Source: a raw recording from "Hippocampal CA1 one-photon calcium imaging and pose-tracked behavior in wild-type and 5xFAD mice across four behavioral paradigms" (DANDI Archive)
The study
The collection holds 201 miniscope sessions from 47 freely moving mice in three open-field paradigms and a contextual fear task. It was made for asking how CA1 cells represent place, movement, objects and context across days, genotypes and treatments (saline or the NMDA-receptor blocker MK-801).

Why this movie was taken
It is one recording of many, not chosen for what it shows. Mouse F19, a 12-month-old 5xFAD (Alzheimer's model) female, is in a 5-min memory test in a chamber first explored two weeks earlier; 7 days earlier it got a footshock there, then MK-801 (0.3 mg/kg). No shock or injection today. Dorsal CA1 is seen through a GRIN lens; GCaMP6s brightens as calcium rises. Left: fluorescence. Right: local dF/F above each pixel's 30th percentile, diffuse background removed, black 0 to white +30.8%; field-wide changes show only on the left. The clip lasts 59.43 s from 38 s into the session, about 0.34 s per frame (10 raw frames averaged, so fast changes are blurred), 2.5 µm pixels, rigid motion correction. The animal is not visible; scoring gives no freezing bouts of 1 s or more, with the body motion index highest at 32-34 s and low from 54 s.

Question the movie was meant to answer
Which spots in the CA1 field change in calcium signal during the test, when and where, and does this vary with the mouse's movement?

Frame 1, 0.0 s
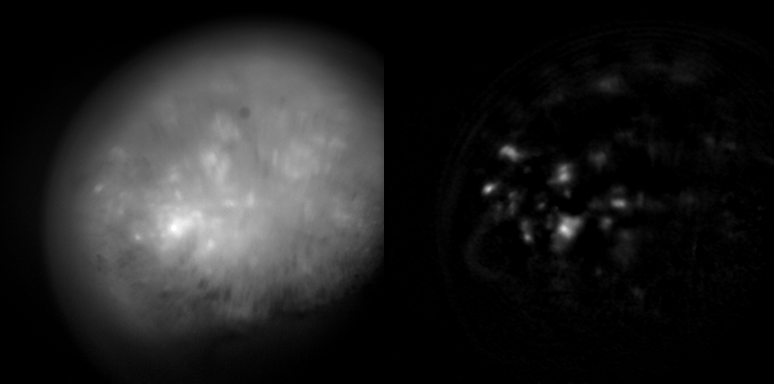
CA1 pyramidal neurons, the output cells of the hippocampus, lie packed in a thin sheet beneath the lens, where CA3 and entorhinal inputs drive them and local interneurons keep firing sparse. When a neuron fires, especially in bursts, calcium enters and GCaMP6s brightens, then fades over about a second or more, so each spot reports recent spiking rather than single spikes. The indicator's CAG promoter is not neuron-selective (astrocytes were labelled too in other work, PMC8426581), so a spot is most likely, but not certainly, a pyramidal cell. In other work, different subsets fire with place, movement and context; here the test is which ones become active as F19 re-explores the chamber where it was shocked, and whether they follow its movement.

At this moment a sparse group is already active: roughly a dozen spots exceed their own baselines, clustered in one part of the field, while most of the tissue is quiet or too blurred to judge. The compact spots, some 20–30 µm across, are probably single somata widened by scatter; the largest, at the edge of the brightest tissue, is wide enough to hold several cells or nearby neuropil. Steady brightness there alone could reflect indicator expression or focus. One frame cannot tell rising from decaying calcium, nor link the pattern to memory, amyloid or last week's MK-801.

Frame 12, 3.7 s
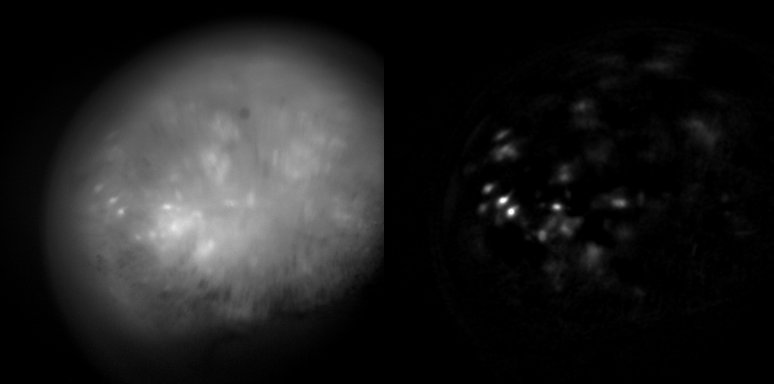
A few CA1 neurons are switched on in turn while others go quiet, so the active group is changing membership within seconds. Two adjacent compact spots, dim at the start, brighten one after the other: the first already by 0.3 s, its neighbour between 0.7 and 1.0 s. A third, near the broad patch, also rises by 0.7 s. The staggered onsets in the neighbouring pair suggest two separately driven cells rather than one blurred source or tissue shift.

All three rise within about a second, stay near their peaks until about 2.5 s, and are now dimming slowly. Such plateaus probably reflect repeated spikes or bursts, drawn out by GCaMP6s's slow decay. The broad patch meanwhile fades steadily, so at least part of its earlier brightness was calcium that is now being cleared. A small spot appears beside the uppermost pre-existing one by 3.0 s.

Scored movement is low in the first 2 s and higher only in the next two, so these cells switched on before that rise rather than after it. In other work, brief runs of firing like these can mark place fields, but without the mouse's position that remains a guess here.

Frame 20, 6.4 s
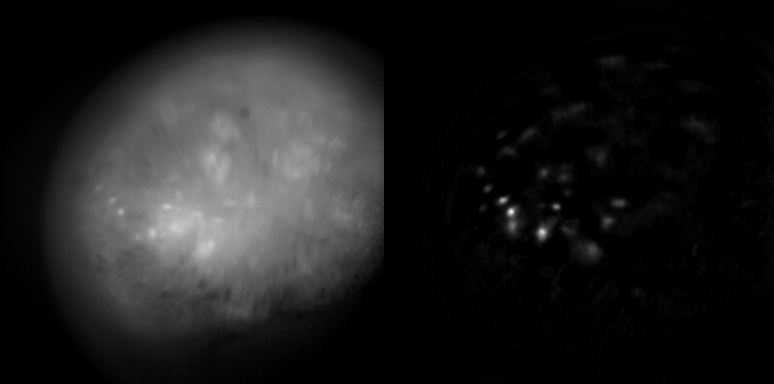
The active CA1 group keeps changing membership, with new cells recruited one after another rather than together. A spot at the margin of the fading broad patch strengthens from 4.0 s and is among the brightest by 6.0 s, while a compact neighbour farther into the field switches on between 4.0 and 4.7 s. By 6.0 s, another spot appears directly beside the earlier neighbouring pair, and a faint one joins farther inward. Such scattered, staggered onsets point to separate inputs driving individual cells rather than one local wave or synchronous burst.

The pair decays unevenly and slowly, its second-activated member dimming more, yet both remain visible. That is longer than a single brief burst would be expected to last in GCaMP6s, so the cells probably kept spiking at a declining rate; slow calcium clearance could contribute.

Elongated signals also appear toward the lens edge, by 4.7 and 5.4 s. They might be dendrites, but edge aberration can stretch somata similarly.

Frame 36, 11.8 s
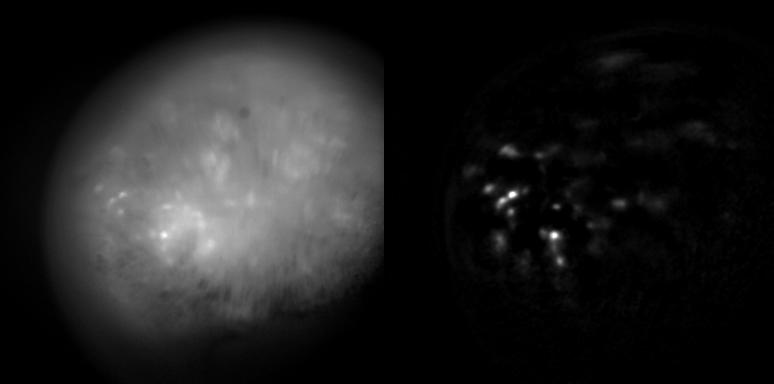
CA1 activity passes to new cells one or a few at a time, while at least one earlier cell comes back on. Between 6.4 and 7.1 s a compact cell lights up abruptly just inward of the early pair. Between 7.4 and 8.1 s, another lights up within a diffuse halo at the near margin of the bright tissue. The halo largely fades by 10.1 s but the core persists, so they are probably separate sources: one soma that keeps firing, and out-of-focus cells or neuropil that were briefly co-active. A broad patch deeper in the field swells at about the same time and then wanes.

From 10.1 to 11.8 s, several cells rise close together. One lights up strongly beside the early pair, and the pair's second-activated member re-brightens while its partner changes little. That supports two independently driven neurons, and renewed calcium entry rather than slow clearance. By 11.8 s, a new bright spot sits about one cell-width from a fading one.

This partial clustering in time suggests some shared input, a weaker case for purely separate drive than I made earlier. Scored movement stays modest throughout, so a burst of movement is not an obvious source for it.

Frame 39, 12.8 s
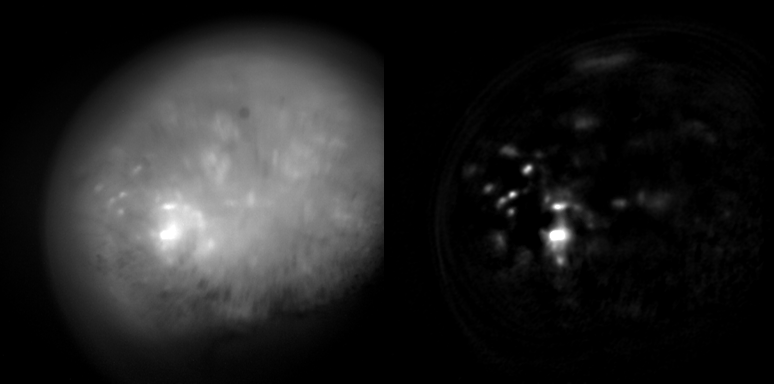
Several neighbouring CA1 sources now surge together, producing the brightest source so far. Between 12.1 and 12.4 s, the spot that had only just appeared at the near margin of the bright tissue becomes intense enough to saturate the dF/F display, and a dimmer spot nearby brightens sharply. A third compact cell, between the early group and the uppermost spots, goes from barely visible to bright by 12.8 s.

The strongest source also spreads sideways and its centre shifts by several micrometres. Raw fluorescence widens too, although its brightest part is clipped as well, so an adjoining cell has probably joined it. Saturation and scattered light could explain some of the widening. Haze around and between the two strong spots may be co-active neuropil or out-of-focus cells.

Meanwhile, the early pair dims slightly, which argues against a focus shift brightening everything. The near-simultaneous onsets strengthen the case for brief shared excitation, perhaps a burst of CA3 or entorhinal drive, but 0.34-s averaging cannot establish true spike synchrony.

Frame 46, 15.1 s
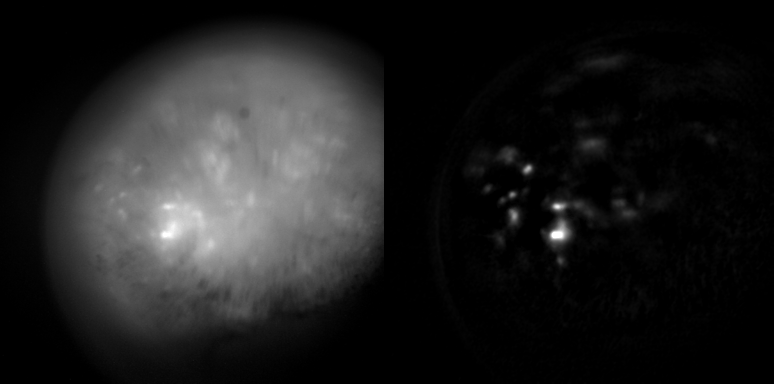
The shared surge passes its peak and CA1 activity shifts to new members. The dominant source is broadest around 13.1 s, then narrows and loses its halo, in raw fluorescence too, as calcium is cleared faster than spiking replaces it. Its core still saturates the display at 15.1 s, so its true decay is hidden; continued firing or simply a very large transient could keep it there. The bright spot nearby, the early pair and the third compact cell dim gradually, with no sign of an abrupt joint shutdown.

Meanwhile, between 13.4 and 14.1 s, a source lights up against the first-activated member of the early pair. Together they stretch about 50 µm, too long for one soma, so probably two cells overlap. Deeper in the field, one diffuse patch fades as another about 50 µm away rises from 14.4 s. The compact cells hold position, so this is a handover between sources, probably out-of-focus cells, rather than tissue movement. Recruitment is again staggered, so the shared excitation was probably brief.

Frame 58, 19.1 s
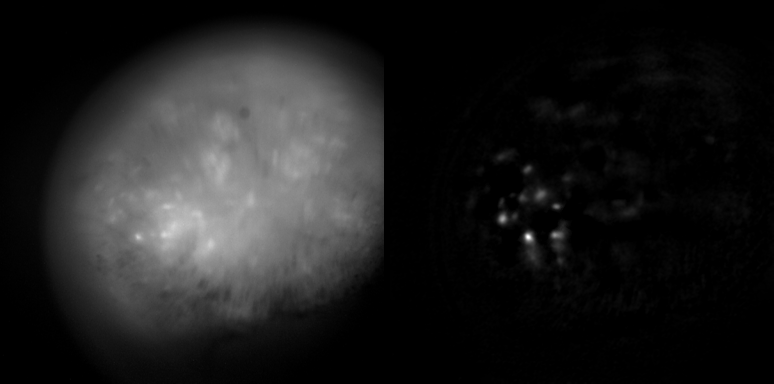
CA1 activity hands over to another set of neurons as the dominant source finally shuts down. That source still saturates the display at 15.8 s, dims clearly by 17.1 s and then trails off slowly, as expected when spiking stops or sharply slows and calcium is cleared. More than three seconds near saturation favours sustained firing over one brief burst.

Before that decline is complete, cells flanking the early pair rise by 16.5 s. Two compact sources follow by 17.1 s and peak near 17.8–18.5 s: one beside the pair's first-activated member, the other between the early group and the fading source. The second is also sharp in raw fluorescence, so it is probably a soma. A diffuse streak running from it is visible slightly earlier, about doubles as the soma ignites, peaks near 17.5 s and then fades along with it. It could therefore be that neuron's dendrite, although its breadth and earlier start also fit out-of-focus cells or neuropil.

Another diffuse source appears nearby at 19.1 s. Such opposite, local changes argue against a focus shift. Sequential inputs plus local inhibition could produce this turnover, but neither is visible.

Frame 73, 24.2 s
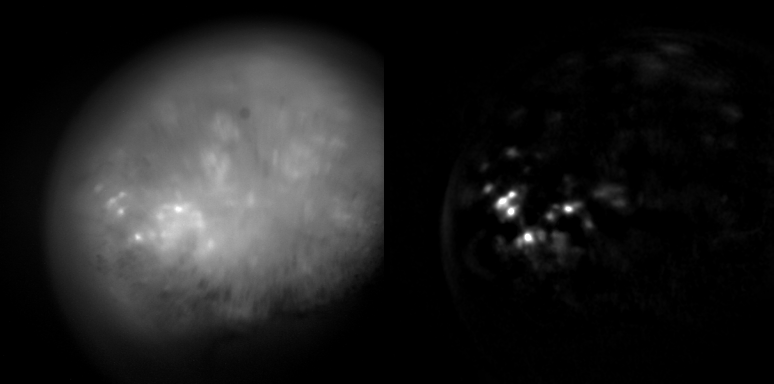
CA1 passes through a brief lull, then much of the early group fires again in a staggered surge, joined by cells farther into the field. Until 21.5 s most compact sources dim as calcium is cleared, while weak, diffuse sources come and go deeper in the field. One early spot at the group's outer side relights by 21.8–22.2 s. By 22.5 s at least four spots in and around the early group have brightened. The two strongest are the first-activated member of the early pair, which saturates the display from 22.8 s, and the cell that had lit beside that pair at 10–12 s; the pair's second member joins them by 23.8 s. Their return at the same places means renewed firing of the same neurons, probably a partly recurring ensemble. Cells farther in follow from about 23 s.

The sharp soma active at 17–19 s had fallen to less than half its peak, but reignites between 23.5 and 24.2 s, showing renewed calcium entry. Its neighbouring streak brightens only weakly and later, so it is probably at least partly a separate source.

Because these sources return in place, tissue shift is unlikely to explain the surge. Shared excitation with cell-specific timing probably does. Scored movement is moderate at 20–22 s and easing as the surge builds, well before the 32–34 s peak.

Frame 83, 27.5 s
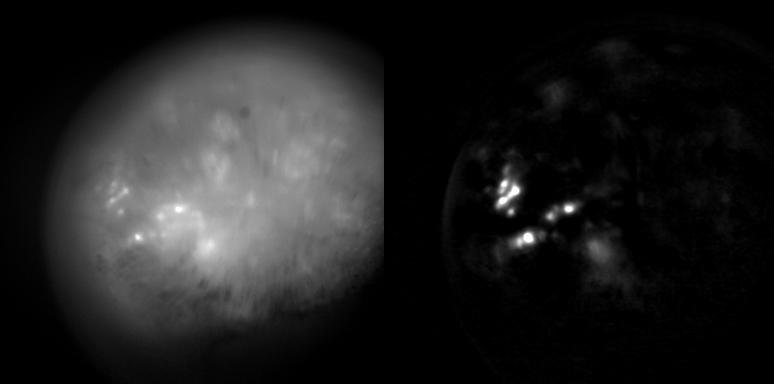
The CA1 surge becomes sustained activity that changes hands within the group, rather than collapsing together. The most intense soma outside the early group grows to saturate the display by 24.8 s and stays there through 27.5 s. A source directly beside it strengthens by 25.9 s, so part of the widening is probably a second cell. Their surrounding haze thins while the compact cores persist, suggesting that out-of-focus cells or neuropil were only briefly co-active.

Within the early group, one source appears at 25.2 s. Another dims until about 25.9 s, then rebounds strongly by 26.9–27.5 s, while the lowest cell steadily fades. Such opposite changes within a few cell widths favour cell-specific drive over focus or movement artefacts. Between 26.9 and 27.5 s, the weaker partner of the bright soma deeper in the field also rises.

A broad source then swells at the edge of the bright tissue, in raw fluorescence too. Lacking a sharp core, it is probably out-of-focus cells or neuropil, so a new input may be arriving.

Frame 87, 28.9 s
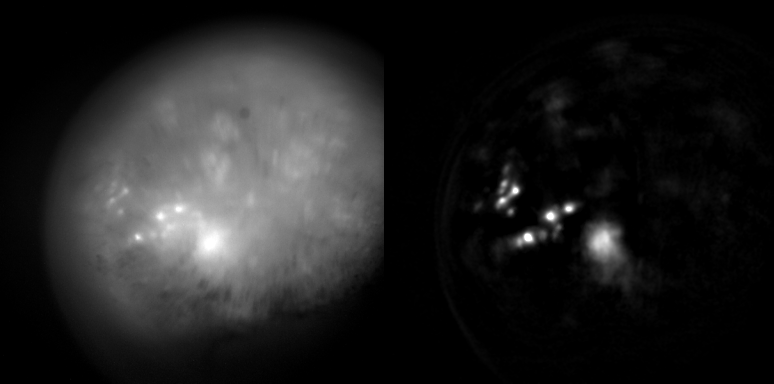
CA1 activity shifts from the early group to a broad source at the edge of the bright tissue, where calcium keeps building. This source, roughly 90 µm across, brightens from frame to frame, most steeply between 27.9 and 28.5 s, in raw fluorescence as well. Too wide for one in-focus soma, it probably combines several out-of-focus cells or neuropil; a single deep cell blurred by scatter is less likely but possible. Its climb over more than a second suggests continued input and spiking rather than one brief burst.

The weaker partner of the bright soma deeper in the field strengthens too, and by 28.5 s is at least as bright as that soma, which is beginning to dim. Two small, faint sources appear just beyond the pair by 28.2 s. Meanwhile the early group fades gradually, as expected when firing slows and calcium is cleared. Compact cells stay sharp and in place while changing in opposite directions, arguing against refocusing. Scored movement is modest and almost flat from 26 to 30 s, so this handover is not a response to the mouse speeding up.

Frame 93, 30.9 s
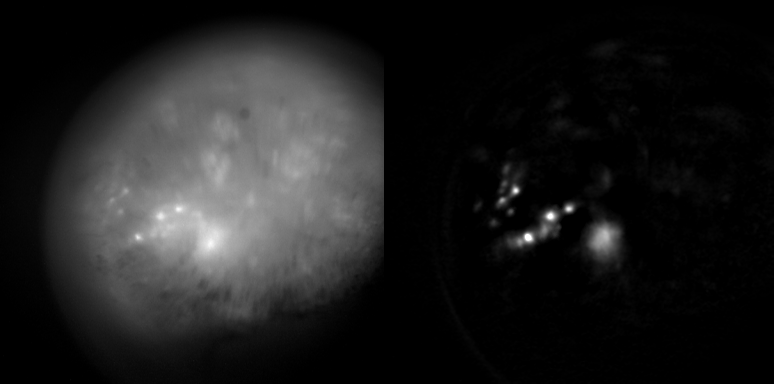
CA1 settles into a slowly waning plateau, with most of the same cells staying active and only modest recruitment. The broad source at the edge of the bright tissue stops climbing by about 29.2 s, then dims gradually and loses its diffuse skirt, so calcium clearance now slightly outpaces entry. Its persistence for roughly two more seconds favours tapering spiking over an abrupt stop, though slow GCaMP6s decay contributes.

The most intense soma outside the early group and the pair deeper in the field remain bright. Between them, an elongated source strengthens from 29.9 s, probably one or two additional cells rather than scatter, because the flanking somata do not brighten with it. A faint compact spot also appears beside the fading early group by 30.2 s, and a weak, curved source emerges above the broad one by 30.9 s.

These local gains amid general decay again indicate cell-specific drive. No new field-wide surge has begun just before the scored movement peak.

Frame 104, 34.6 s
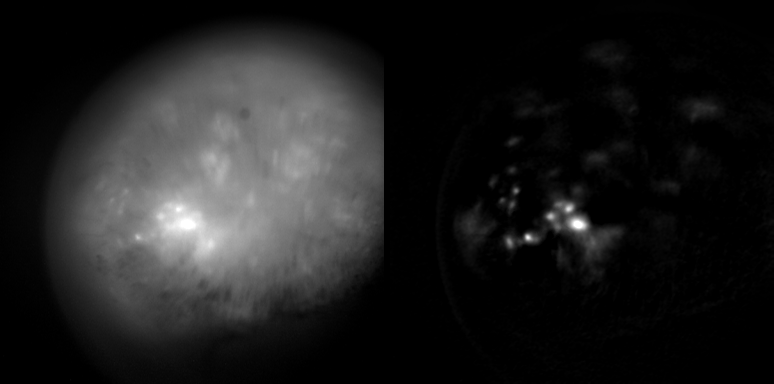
During the scored movement peak (32–34 s), CA1 shows no general surge. Most active cells keep waning while one strong new source ramps up. This compact source emerges between the deeper pair and the broad source at 32.2 s, strengthens steadily, and saturates the display by 34.6 s, bright in raw fluorescence too. A climb of over two seconds suggests repeated, probably accelerating spiking in a soma rather than one burst. Meanwhile the broad source keeps fading, so the newcomer is not merely its re-brightening.

Elsewhere the most intense soma dims while a neighbouring cell about 50 µm away brightens severalfold between 30.6 and 32.2 s, then slowly wanes. Within the early group one elongated source peaks near 31.6–32.2 s. Both smaller gains began as movement was climbing toward its peak.

Only from 34.3–34.6 s do small sources around the deeper pair, and diffuse patches toward the lens edge and deeper, light up together. This may be shared input arriving at the end of the movement; because the diffuse patches are blurred, slight tissue or focus motion could contribute there. One coincidence cannot establish movement tuning.

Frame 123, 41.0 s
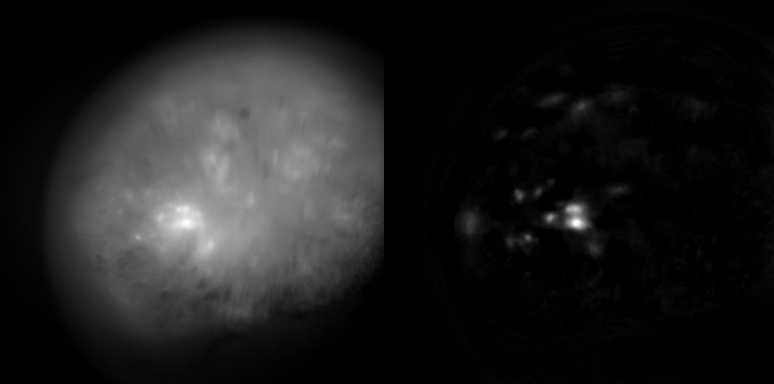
The dominant CA1 source stays bright well past the scored movement peak, while other cells switch on around it in turn. It is widest at 35.6–36.6 s, then narrows and its glow shrinks in raw fluorescence too, yet its core still saturates the display at 41.0 s. More than six seconds near saturation suggests sustained spiking that is now tapering; a clipped, slowly cleared transient could add to it. Beside it, the inner member of the deeper pair fuses into a bright bar by 36.6 s as another soma lights up against it. The pair's other member stays separate, fades, and then re-brightens from 38.6 to 40 s, showing renewed calcium entry.

Between 36.6 and 37.6 s, two adjacent spots flare within the early group as several earlier members fade. The uppermost spot brightens by 36.6 s and a neighbour joins by 38.9 s, with a source inward of the pair. Most of these newcomers are fading by 41.0 s.

The diffuse patches near the dominant source recede, but the one at the lens edge grows until about 37 s and persists. Scored movement is again high at 36–38 s, second only to the peak, so these onsets cannot separate movement-linked recruitment from cell-specific drive.

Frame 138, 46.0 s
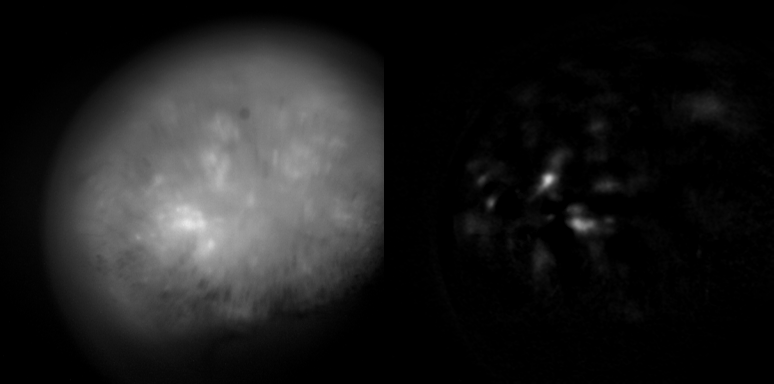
CA1's dominant source finally winds down, and activity passes to a different neuron nearby. The source drops below display saturation by about 41.6 s and then fades over several seconds, along with the deeper pair and most of the early group. So gradual a loss suggests tapering spiking on top of slow calcium clearance. The source also grows a shoulder on its inward side from 44.3 s and is lopsided by 46.0 s, so an adjoining cell probably outlasts it. A small spot just beyond this shoulder had switched on by 42.6 s.

A compact source toward the lens edge lights up at 44.3–45.0 s. Between 45.0 and 46.0 s a bright soma then appears, visible in raw fluorescence too, about one cell-width from a fading member of the group. This abrupt onset suggests a burst, unlike the earlier two-second ramp. The streak running from it begins a few tenths of a second before the soma, which favours out-of-focus cells over its own dendrite, although dendritic input leading the soma is possible.

Diffuse patches change at the same time, so slight defocus may contribute there. Scored movement is falling through 44–46 s, so the new soma's firing does not follow a rise in movement.

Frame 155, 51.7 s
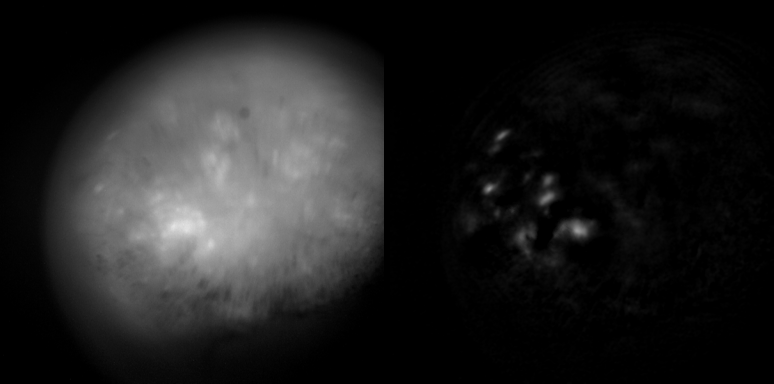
CA1 activity is handed along again. The soma that ignited at 45–46 s peaks near 47 s and then dims over several seconds, as spiking slows and calcium is cleared. Its streak is nearly gone by 48.0 s while the soma is still bright, which weakens the dendrite reading and favours out-of-focus cells, although thin dendrites can clear calcium faster than somata.

An adjacent cell, faint at first, rises between 49.0 and 49.7 s and outshines that soma by 50.7 s. Nearer the lens edge, two elongated sources appear by 47.0 s and one sharpens by 48.0 s, in raw fluorescence too.

The adjoining source beside the earlier dominant cell brightens sharply from 48.0 s and is brightest at 48.7–49.7 s. It is centred about 20 µm from that cell, which itself keeps fading apart from a slight bump, so a neighbour has fired rather than the old source restarting. As it fades, a compact cell of the early group, also bright at the start of the clip, switches back on by 51.7 s, within the 50–52 s interval when scored movement rises again. A mottled patch also appears beside a dark gap; slight tissue or focus shift could contribute there.

These staggered changes again favour cell-specific drive, with no field-wide surge.

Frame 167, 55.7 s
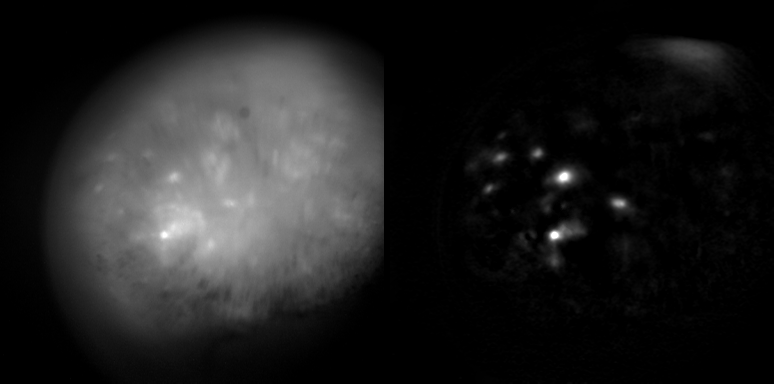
CA1 recruits several strong somata one after another around the fall in scored movement at 54 s, and most return at places that were active earlier. An inward cell, bright at the clip's start, switches on by 52.4 s and climbs in steps to a peak near 55.4 s. Another, next to the fading pair of adjacent cells, appears at 53.7 s and saturates the display from about 54.7 s, probably through repeated bursts.

A third, at the edge of the waning adjoining source, lights up moderately at 52.0 s, fades, then jumps to saturation between 55.1 and 55.7 s and shows sharply in raw fluorescence. It lies where the dominant source of 12–16 s lay, so it is most likely the same neuron firing again, in an intense burst. A smaller cell joins at the same time, while an early-group member peaks near 52.4–53.1 s and fades.

The first two began before movement dropped, but the strongest burst came at low movement, which weakens simple movement scaling. In other work, immobile CA1 cells keep coding location (PMC13400744) and also fire in brief ripples, but onsets spread over three seconds are not one such event. The growing glow at the far lens edge has no cellular core, so defocus or background change is likelier there.

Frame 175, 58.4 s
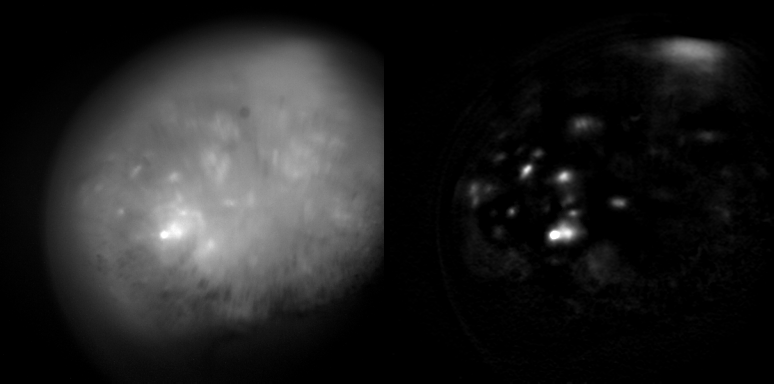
CA1 keeps recruiting cells while scored movement stays low, and the bright soma at the edge of the bright tissue goes on firing. That soma saturates the display throughout, so its abrupt onset has become probable sustained spiking. Beside it, the fading diffuse source develops a distinct second core about 35 µm away by 58.1–58.4 s, in raw fluorescence too, so an adjoining cell has probably joined. Small spots appear just beyond them at the same time.

Around the early group, an elongated source emerges at 56.7 s and strengthens until about 58.1 s. It sits exactly where a compact cell joined the surge at 12.4–12.8 s, so it is probably that neuron again. The first-activated member of the early pair also relights, peaks by 57.1–57.4 s and then fades. Two members of the earlier surge are thus firing again beside cells that were not, so the ensemble recurs only in part. The soma that peaked near 55 s and the inward cell dim gradually as firing slows and calcium is cleared.

Diffuse patches also rise by 58.4 s, and the far-edge glow keeps growing; neuropil activity or defocus could explain these. The compact, staggered onsets better fit cell-specific drive and, at low movement, again argue against simple movement scaling.

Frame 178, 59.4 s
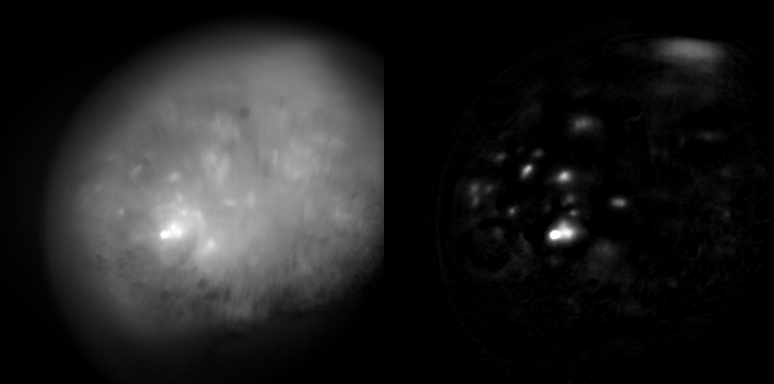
CA1 enters no new surge as the clip ends. The cells already recruited hold their activity or wane slowly, while the pair at the edge of the broad source keeps calcium high. Its first soma still saturates the display, nearly four seconds after its onset, which favours repeated spiking. The adjoining cell brightens and fills in by 58.8–59.1 s, so it is probably still firing too, although scatter from its neighbour adds to it.

The elongated source, the inward cell and the lowest small spots dim only slightly, as expected from slow calcium clearance. The diffuse patches beside and beyond the pair fade within a second. One leaves a mottled ring around a dark centre, so slight tissue or focus shift probably contributed there. The far-edge glow also stops growing and weakens a little.

Across the minute, CA1 activity has passed among small, overlapping groups, with strong firing before, during and after the movement peak. That argues against simple movement scaling, but place or memory coding remains untested.

